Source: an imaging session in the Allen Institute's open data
# A motor cortex neuron that is cut short by its own success

For 48 minutes, one neuron in a mouse's motor cortex had a job: whenever it became active, a water spout moved toward the mouth. It did the job poorly. It fired in brief bursts, won 28% of its trials, and was winning no more often at the end than at the start. Then the task was switched off while the microscope kept running, and the neuron became three times as active as it had been while its activity earned water.

Part of the reason appears to be that the spout worked against the cell that drove it. A movement of the spout excited most of the other recorded neurons, often drew a lick from the mouse, and tended to cut short the burst that had caused it. This is one session in one mouse, but it suggests how a cell's existing place in the circuit can limit its use in a brain–computer interface.

## The circuit and the task

The upper layers of motor cortex (layer 2/3) receive input from sensory cortex and thalamus and pass activity to the deeper cells that project to the brainstem and spinal cord. Their neurons therefore respond to events as well as taking part in actions.

Twenty hand-picked cells were imaged about 19 times a second, 125 µm below the surface of primary motor cortex, in a head-fixed, four-month-old female. She carried the red calcium indicator jRGECO1a in a Thy1 transgenic line (Dana et al., 2018, PLoS One), so the cells are presumably excitatory neurons. Her noradrenaline axons had also been targeted with a second indicator, but the signals are assumed to come from the first. Activity is given as ΔF/F, the fractional rise in brightness above rest, and its timing against behaviour is good to about 0.1 s.

One cell, called here the control neuron, controlled the spout. The other 19 are its neighbours. Each trial began with the spout withdrawing and a tone sounding. When the control neuron's brightness crossed a fixed threshold, roughly 70% above rest, the spout advanced about 0.1 s later in steps of 0.68 mm, which came faster the brighter the cell. Nine steps within 10 s carried it past a reward line, where a lick released water. The mouse won 74 of 263 trials.

In published work with this task, mice typically improve within tens of trials, and the control neuron gains more activity than the cells around it (Daie et al., 2026, bioRxiv preprint). How much training this mouse had already had is unknown.

## The control neuron did best when the task stopped

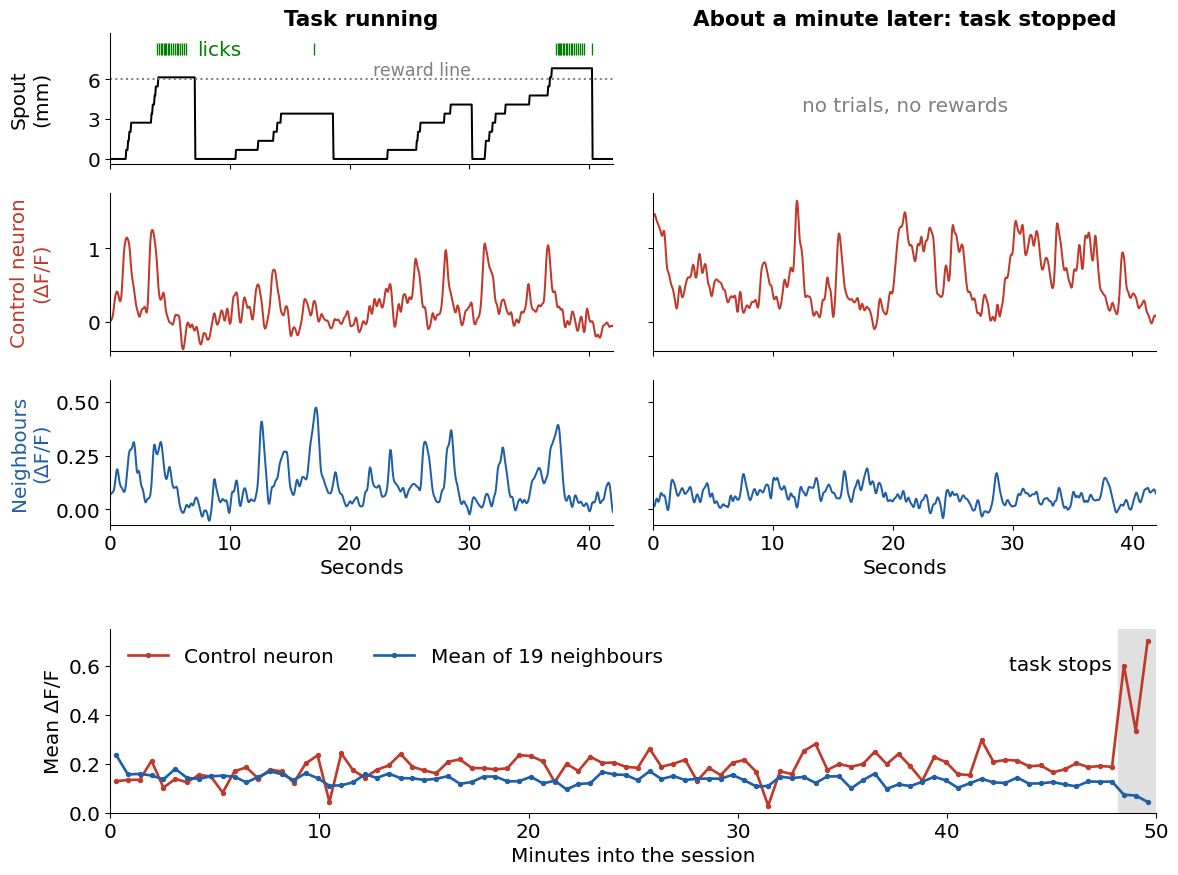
During the task the control neuron was above threshold 8% of the time. In the 102 s recorded afterwards, it was above threshold 36% of the time. No equally long stretch of the task exceeded 12%. Its mean ΔF/F rose from 0.18 to 0.55.

The cell did not start bursts more often: it made about 9 a minute afterwards, against 11 during the task. Its bursts lasted longer. The median burst within a trial lasted 0.72 s. The 16 bursts after the task had a median of 2.5 s, and the longest ran for 8.5 s.

The neighbours went the other way. Their mean activity halved, and their joint bursts, which had come 12.5 times a minute, occurred only twice in the whole period. A general brightening of the image cannot produce these opposite changes. Nor did the cell drift into better focus, since the rise was complete in the first 20 s, while the tissue was still in the same position.

The simplest reading is that the cell could sustain activity for seconds, and that something in the task kept interrupting it. But this was a single episode with no record of behaviour. The spout is assumed to have stopped, and the mouse may have changed posture or state.

## A moving spout ends the burst that moved it

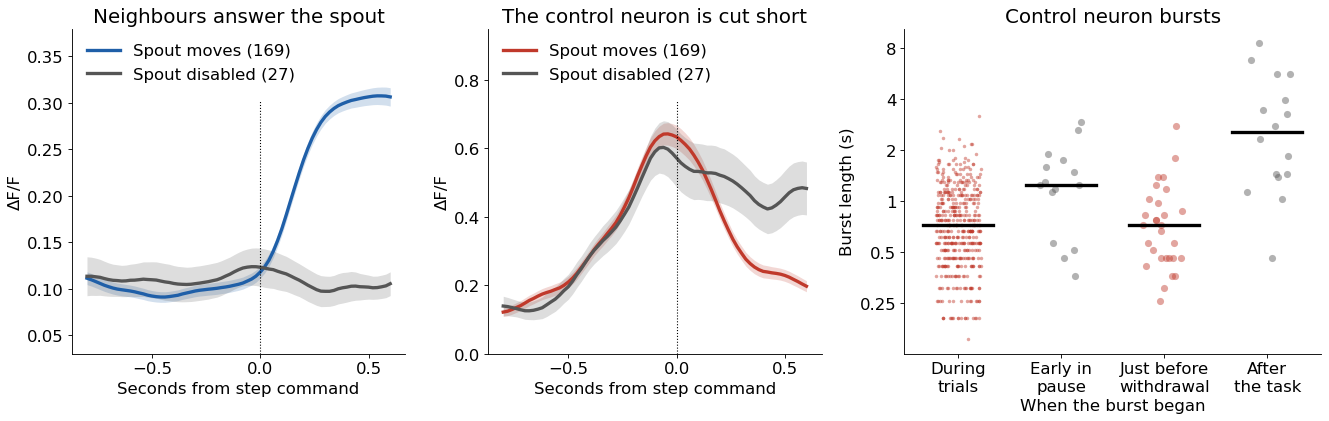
The task contained a better test. After each missed trial came a pause of about 1.3 s in which the control neuron still issued step commands but the spout ignored them. On 27 occasions a fresh command fell early in this pause. These can be set against 169 commands from the last few seconds of trials, which did move the spout.

Up to the command, the cell behaved alike in both cases, with ΔF/F of about 0.5. About half a second later it still stood at 0.45 if the spout had stayed put, but had fallen to 0.22 if the spout had moved (p < 0.01). The difference remained after allowing for the spout's position. The 15 bursts that began in the first half of the pause lasted a median of 1.24 s. The 29 that began in the second half, just before the spout withdrew for the next trial, lasted 0.72 s, no longer than bursts within trials.

A still spout let bursts continue, but did not guarantee them. The cell's average activity rose only modestly toward the end of the pause, and three pauses in four passed without a new burst. The cell also had quiet spells with little to interrupt it. In a 109 s lull about half an hour in, with no licks recorded, it was above threshold only 2% of the time, and even after the task it was nearly silent for 26 s. It seems to need a separate drive, perhaps one present when the mouse is alert and waiting.

Inhibition is a plausible brake. In whisker motor cortex, layer 2/3 neurons hyperpolarize as whisking begins, and about half reduce their firing. Stimulating sensory cortex produces brief excitation there, followed by strong inhibition (Sreenivasan et al., 2016, Neuron). Either the sensation of the spout or the mouse's reaction to it could act in this way. Calcium signals cannot distinguish added inhibition from withdrawn excitation, so the mechanism remains a guess.

## The neighbours follow the spout

At first sight the control neuron appears to lead the local circuit. Its activity was almost unrelated to the neighbours' mean at the same instant (correlation 0.08), but predicted it well 0.7 s later (0.46). That could be mistaken for excitation spreading from one cell to the rest.

The link ran through the apparatus. Commands that moved the spout raised the neighbours' mean ΔF/F by 0.18. Commands that did not move it changed nothing (−0.01). After the task, the delayed correlation vanished (−0.13). Steps triggered by the faintest flickers of the control neuron evoked almost as much response as the rest, 0.12 against 0.13.

The response was widespread and fast. Across 325 isolated single steps, 17 of the 19 neighbours were excited far beyond chance. The population reached half its peak in about 0.14 s. Individual cells took from 0.10 to 0.43 s, in an order that held across separate sets of steps. The spout's withdrawal at the start of a trial, which the control neuron did not cause, evoked a similar early pattern across cells (correlation 0.89) at the same speed, though only half as strongly after a reward as after a miss. The early response thus follows movement of the spout in either direction.

It needed no tongue contact, since it was 0.11 when the spout was out of reach. It was also 0.11 in moments when the brain had shifted sideways by less than half a micrometre, which argues against a motion artefact. Over seconds it adapted only mildly. A step coming 1 to 1.5 s after the previous movement added about a third less than one after a long gap, but it started from a higher level and reached nearly the same height.

Touch is a plausible source, because in the published apparatus a pole on the spout gives feedback through the whiskers (Daie et al., 2026). The sound of the motor, or a quick twitch of the face, would fit as well.

## The circuit marks the start of licking, with or without water

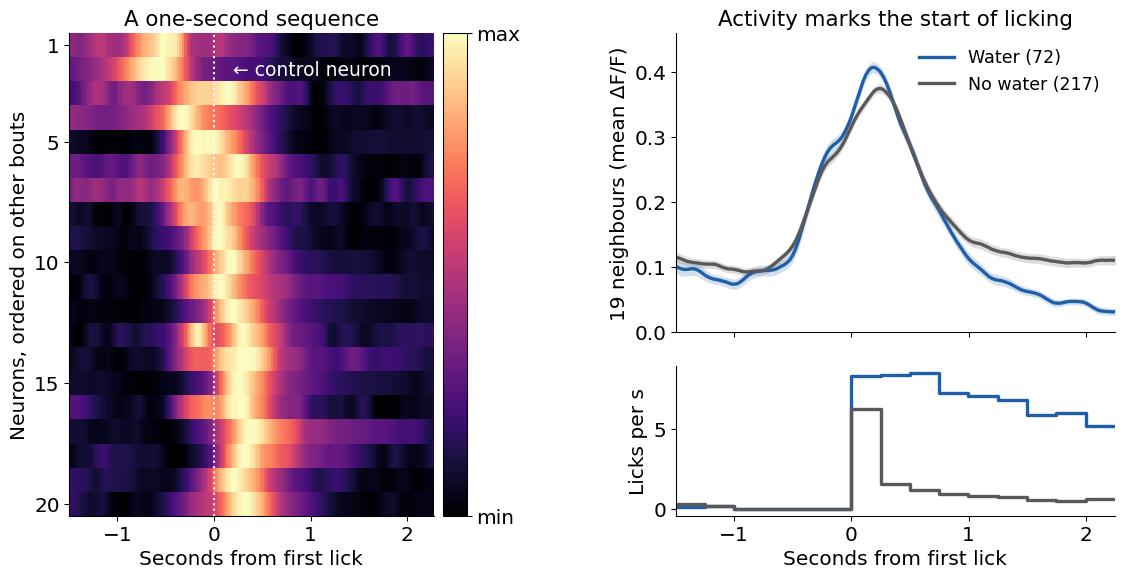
The mouse did not wait for the reward line. Three quarters of her licking bouts brought no water. A single step was followed by a lick 23% of the time when the spout had already advanced 2 mm, and 73% of the time at nearly 5 mm, though only licks that touched the spout were recorded. The tongue typically arrived half a second after the step.

Around the first lick, the cells peaked in a sequence lasting about a second. The control neuron and one neighbour came first, 0.6 s before contact. A few fast responders to the spout followed, and the largest group peaked up to 0.35 s after contact. The order was reproducible between separate sets of bouts (rank correlation 0.85), but its opening was imposed by the apparatus: the control neuron moved the spout, and the spout drew the lick. Before the 50 bouts with no step in the preceding second, the control neuron stayed near rest (0.04, against 0.75 before the others). The neighbours still burst, reaching 0.26, so their later activity does go with licking.

Water made little difference to this burst, which was under way before any arrived. The neighbours averaged 0.34 at the start of rewarded bouts and 0.32 at the start of dry ones, with almost the same pattern across cells (correlation 0.93). Nor did they stay active as licking went on. Between one and two seconds after water arrived, the mouse was still licking about six times a second, yet their activity had fallen to 0.07, half their task average of 0.14.

What did matter was whether the mouse acted. With the spout well within reach and no recent licking, a step followed by a lick evoked 0.20, and a step without one evoked 0.12. The later part of the sequence probably reflects launching an attempt, including any accompanying movement of the face or forelimbs, while steady drinking is left to brainstem rhythm generators. The brain shifted by about 1 µm as licking began, so this later activity is less securely free of motion than the early response to the spout.

## Early attempts slow the second half of the approach

A typical burst of the control neuron bought two steps, so most wins needed several bursts. These became scarcer as the goal approached. The cell started 15 bursts a minute while the spout had advanced less than 2.5 mm, but only 6 a minute once it was beyond 4 mm. Of 189 misses, 148 ended with the spout already within reach of the tongue. They did not pile up at the line: 60 were one or two steps short, and as many were three or four short.

The cell could simply prefer a distant spout, but the data go against that. In moments when neither a lick nor a spout movement had occurred for 1.5 s, it started 17 bursts a minute with the spout far away and 19 with it near. The deficit was confined to the aftermath of movements and licks. One to two seconds after a dry bout began, the cell's activity was 0.05, under a third of its task average. At a similar delay after steps that brought the spout equally near but drew no lick, it was 0.18.

This suggests a trap. The control neuron brings the spout within reach of the tongue before it reaches the reward line. The mouse tries for it, and the attempt quiets the one cell that could finish the job.

## A win makes the next win less likely

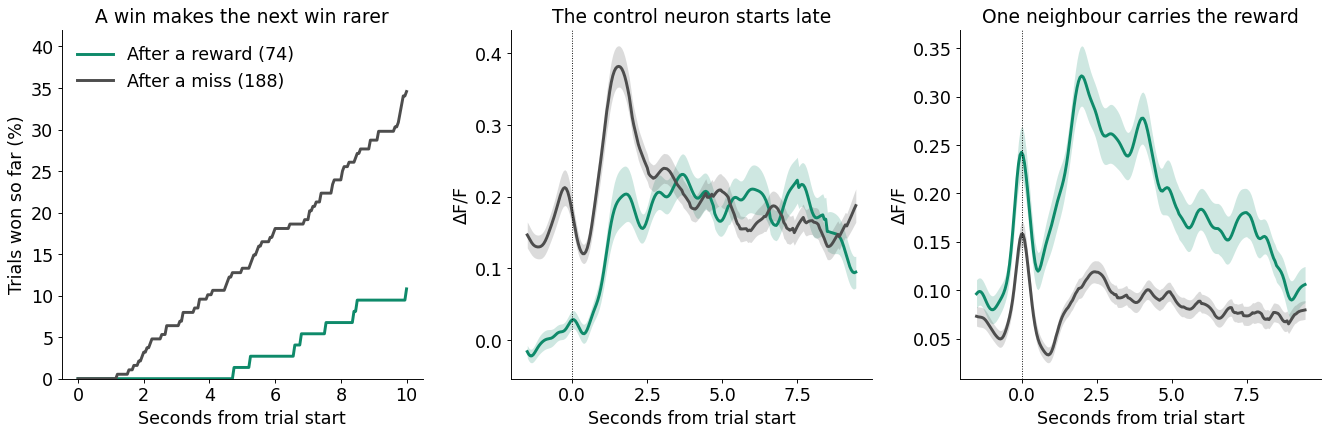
The mouse won 35% of trials that followed a miss (65 of 188), but only 11% of those that followed a reward (8 of 74; p < 0.001 against shuffled trial order). The effect appeared in both halves of the session and was clear for only one trial. Two trials on, the rates were 27% and 28%.

Much of the loss came at the start. After a miss, the control neuron tended to burst about 1.5 s into the new trial. After a reward it entered the trial at resting brightness, and that early peak was largely absent. Over the first 2.5 s it averaged 0.11 instead of 0.26, and in the first 3 s the spout made 1.2 steps instead of 3.2. For the rest of the trial, the cell's mean activity did not differ.

The cell fell silent during drinking, and the next trial began only 2.9 s after the water, probably before the mouse had returned to waiting. Brief dry licking had much less effect: misses that ended with licks were still followed by 31% wins. The dependence on the previous trial therefore need not involve any strategy. A slow recovery from drinking would be enough.

## One neighbour carries the reward into the next trial

One cell showed the opposite, and longer, after-effect. It was fairly quiet during drinking, but became active once the next trial was under way. From 1 to 6 s into that trial it averaged 0.24 after a reward and 0.10 after a miss. Its response to a single spout step doubled, from 0.12 to 0.26. The elevation faded some 10 to 12 s after the water.

Given one trial of each kind, this cell alone identified the one that followed a reward 85% of the time, and did about equally well in both halves of the session. It was the strongest of the 20, but the whole group reached 92% on held-out trials. Dry licks and near misses did not reproduce its response, and differences in spout steps and licks did not account for it.

In layer 2/3 of whisker sensory cortex, responses to a recently rewarded whisker are known to be boosted (Ramamurthy et al., 2025, Nature Communications). Something similar may reach this cell. It could equally be following swallowing, or an adjustment of posture after drinking, neither of which was recorded.

## Over the session, bursts became more frequent but no longer

Performance was flat, at 28%, 29% and 27% across the thirds of the session. The control neuron nevertheless changed. Its burst rate climbed from 8.5 to 11.3 to 13.0 a minute, and its mean ΔF/F rose by 24% from the first third to the last. Over the same period, 18 of the 19 neighbours declined, the group mean fell by 14%, and the response to a step shrank by about 30%. Their resting brightness also fell by 7%, so a fading signal may contribute. The exception was the neighbour that shared the control neuron's early place in the sequence, which rose by a similar amount, though erratically. The mouse kept drinking at about seven licks a second.

Two things may have kept the gain from paying off. The cell's resting brightness dimmed by 4%, leaving its average raw brightness unchanged. Against a fixed threshold, its time above threshold rose only from 7.7% to 8.7%, where it would otherwise have reached about 10.7%. And its bursts within trials were just as short at the end as at the beginning, with a median of about 0.7 s in both.

The selective rise resembles the sparse learning reported for this task. Without a gain in rewards, or a comparison session, it could also be a slow change in the mouse's state. Either way, bursts started more often but ended just as soon.

## What this session suggests

The measurements show a control neuron whose bursts were shorter when they moved the spout, surrounded by cells that responded to that movement and to the start of licking. The cells were few and hand-picked, and their signals include light from surrounding tissue, so the proportions should not be extended to motor cortex as a whole.

The interpretation is that the interface was attached to a cell active during waiting, whose activity ends when something happens and the animal responds. The feedback meant to teach the cell then also acts as a brake on it. If so, delaying the spout's movement by a second should lengthen the bursts, and keeping the spout beyond the tongue's reach until the final step should rescue many of the near misses.

